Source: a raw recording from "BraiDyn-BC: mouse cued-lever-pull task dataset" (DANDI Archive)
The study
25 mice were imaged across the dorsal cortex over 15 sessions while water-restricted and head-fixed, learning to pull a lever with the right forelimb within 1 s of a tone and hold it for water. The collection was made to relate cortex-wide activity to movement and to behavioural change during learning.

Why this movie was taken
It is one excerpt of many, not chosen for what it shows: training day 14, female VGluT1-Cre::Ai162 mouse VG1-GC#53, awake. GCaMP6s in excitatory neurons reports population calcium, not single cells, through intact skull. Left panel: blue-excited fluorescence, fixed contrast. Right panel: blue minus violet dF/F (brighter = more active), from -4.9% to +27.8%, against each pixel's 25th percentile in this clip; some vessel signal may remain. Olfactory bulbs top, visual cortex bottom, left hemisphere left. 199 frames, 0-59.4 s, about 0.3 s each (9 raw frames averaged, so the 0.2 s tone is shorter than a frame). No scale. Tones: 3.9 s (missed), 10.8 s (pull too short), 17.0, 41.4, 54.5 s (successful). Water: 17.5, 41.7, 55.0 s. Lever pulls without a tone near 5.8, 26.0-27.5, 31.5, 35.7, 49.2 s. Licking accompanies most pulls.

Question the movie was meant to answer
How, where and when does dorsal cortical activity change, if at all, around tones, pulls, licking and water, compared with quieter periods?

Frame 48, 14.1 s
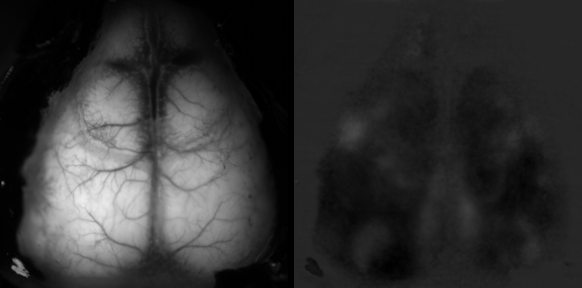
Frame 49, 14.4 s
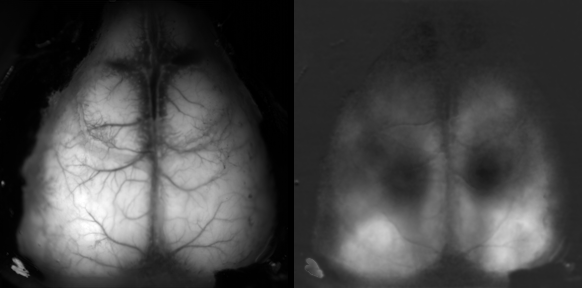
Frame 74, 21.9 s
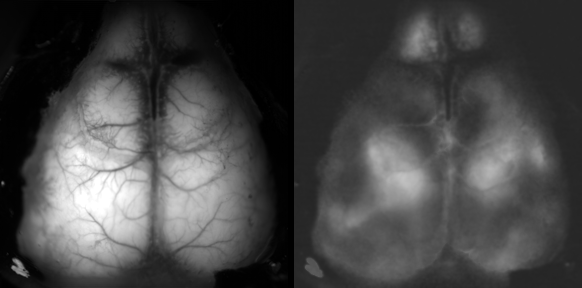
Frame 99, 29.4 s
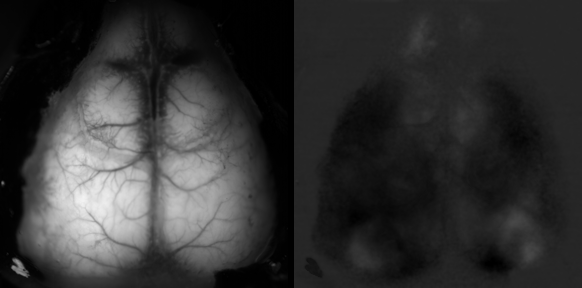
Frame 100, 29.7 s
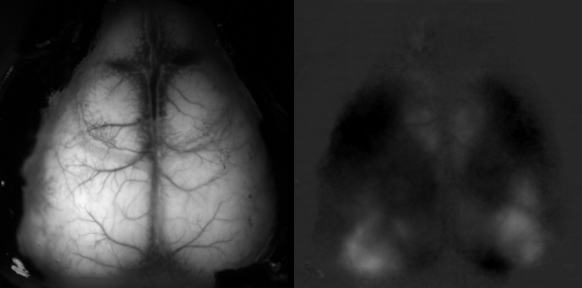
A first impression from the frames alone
Pulls recur about every 4-9 s with or without a tone, and two tone-paired pulls start only 0.1 s after the tone. From the logged events: pulls begin near 5.8, 10.9, 17.3, 26.0, 31.5, 35.7, 41.5, 49.2 and 54.8 s. Those near the 10.8 and 41.4 s tones start about 0.1 s later, against 0.3 s for the other two. Seen: the frontal surge is already present in the 41.4 s tone frame and resembles the uncued one at 35.7-36.0 s. Inference: the mouse may be pulling to an internal timer, so some 'cued' successes may be self-initiated pulls that met a tone, which would change what a cue-evoked response means here. The task's own waiting period could also impose the spacing.

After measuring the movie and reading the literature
Mice mostly react to the tone, not by chance
In one-minute excerpts from three mice, 21 of 23 tones were followed within 0.4 seconds by a lever pull, far more than the animals' many uncued pulls would give by chance, so most cued pulls look like quick reactions to the sound, although the main clip alone has too few tones to show it.

The test that would settle this, full-session latencies with raw 30 Hz frames, cannot be run here, and the main clip alone cannot settle it: four of five tones drew a pull, compatible with chance at the upper bound of its uncued pull rate (p=0.35). What follows rests on five excerpts from three mice late in training.

The reader's numbers hold. Latencies are 0.1, 0.3, 0.1 and 0.3 s, with one tone missed. The "4-9 s" rhythm is less secure: three re-pulls were left out, and the longest interval contains a five-second hold. Tones arrive 3.4-5.1 s after the previous pull ends, 16 of 17 at 4.5-5.1 s, close to the task rule: a 3-4 s wait after each trial, extended by a pull. Much of the regularity therefore belongs to the task, though a loose timer remains possible.

If tones merely met self-timed pulls, latencies would spread over the 1 s window. Instead 21 of 23 tones drew a pull, all 21 within 0.4 s. Arbitrary moments at least 3 s after a pull catch one within a second about a third of the time. Even the upper bound on the late uncued rate is rejected (p=7e-4; same mouse p=7e-3). Across the whole main session 89 of 165 trials were rewarded, itself above these chance levels.

Some measurements go the other way. The clips are richer in reward than their sessions (18/23 against 51%, p=0.007), so 21/23 may be flattering. One session of this mouse, 71 of 195, is not above chance on rewards alone, although rewards exclude short pulls. Up to 3.8 of the ten 0.1 s pulls could be self-initiated at the upper bound.

In the pixels, frontal cortex goes from -4.0% in the last pre-tone frame to 17.8% in the frame that begins with the 41.4 s tone. Averaging nine raw frames makes the surge look simultaneous with the tone; it does not show a surge before it. The other 0.1 s trial has no jump. Before the tone, frontal signal rises by over 2% in four of 20 trials and falls by as much in four, with no difference by latency (p=0.31) or cueing (p=0.50). This is a weak null. The large uncued surge at 35.7 s shows that size does not mark cueing.

Fast cue latencies are known: a related bimanual task reports a mode near 160 ms. That the sound causes each pull, and whether the shortest are anticipatory, remain untested. The caution is fair; the inference is not supported.

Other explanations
1. Most cued successes are self-timed pulls meeting a tone: about 4%. For: frequent uncued pulls (0.25/s beyond 3 s in this mouse, 0.29/s pooled); rewarded fraction near chance in day 13; main clip alone cannot reject it. Against: 21 of 21 hits by 0.4 s, and the tests above.
2. A minority of hits are coincidences: about 80%. At point rates chance gives 0.8-1.0 of 16 (same mouse) or 1.3-2.0 of 23 (pooled) pulls within 0.2 s, against 7 and 10 logged at 0.1 s; at upper bounds up to 2.4 and 3.8 (p=5e-3, 2e-3). So roughly 10-20% of the 0.1 s pulls, and at the limit a third or more, could be self-initiated. Which ones is untested; in the main clip 2 logged vs at most 1.2 expected (p=0.35) settles nothing for 10.8 or 41.4 s.
3. Temporal expectation primes a cue-triggered reaction: 40-50%, compatible with the best explanation. For: tones come at a learnable time; the pooled uncued rate is highest at 4-5 s (0.45/s, 7 pulls in 15.4 s), and in mouse 969 from 3.9 s it is 0.80/s, 4 pulls in 5.0 s. Mixed: the last pre-tone frontal frame rises by more than 2% in 4 of 20 cued trials (8.5, 5.6, 3.1, 2.4%) and falls by more than 2% in 4 of 20; mean z -0.21 at 0.1 s latency (n=10) vs +0.23 at longer (n=10), p=0.31; cued vs uncued p=0.50. A weak null.
4. Artefact: the frontal jump far exceeds off-brain SD (0.05%) and is in the uncorrected left panel (97 to 113 grey levels). Frame averaging alone makes the surge look simultaneous with the tone.

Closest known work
Nearest: PMC12370711 (opened in passages): related sound-cued bimanual lever task, 1 s window, 2.5-3.5 s interval, pull-imposed delay; latency histogram mode about 160 ms in a representative session, latency falling with training. Same: fast cue latencies. Differs: two levers, 1.6 mm threshold. Left as new: only a chance-corrected latency count in five excerpts, which is a check on the data, not a finding.
PMC12307678 (opened): source; same task and interval rule.
PMC13418543 (passages): same push cued or self-paced in mice, reaction 0.30 vs 6.0 s; striatum, separate blocks.
PMC9671502 (passages): self-initiated pulls with a 3 s lockout, learned by four of six mice; no tone.
PMC12005370 (passages): rats, premature versus reactive lever release, deadline model.
PMC13738511 (opened, abstract-length text only): preprint; resting rotational phase at a randomly timed cue predicts whether the mouse pulls; the text available did not name this dataset.

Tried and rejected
Pre-tone frontal ramp by latency, and cued versus uncued: no difference, individual trials mixed. The 10.8 s trial as a second surge in the tone frame: none. Regular timer: same-mouse uncued gaps vary (CV 0.34) and are cut short by tones, so a loose timer is not excluded. Main clip alone, and mouse 969 alone from 3.9 s (5 of 5 hits, p=0.50 at the upper bound): too few tones. Full-session latencies and raw 30 Hz frames: not reachable. Main-clip pseudo-tones at least 4 s after a pull: 2 samples, not used.

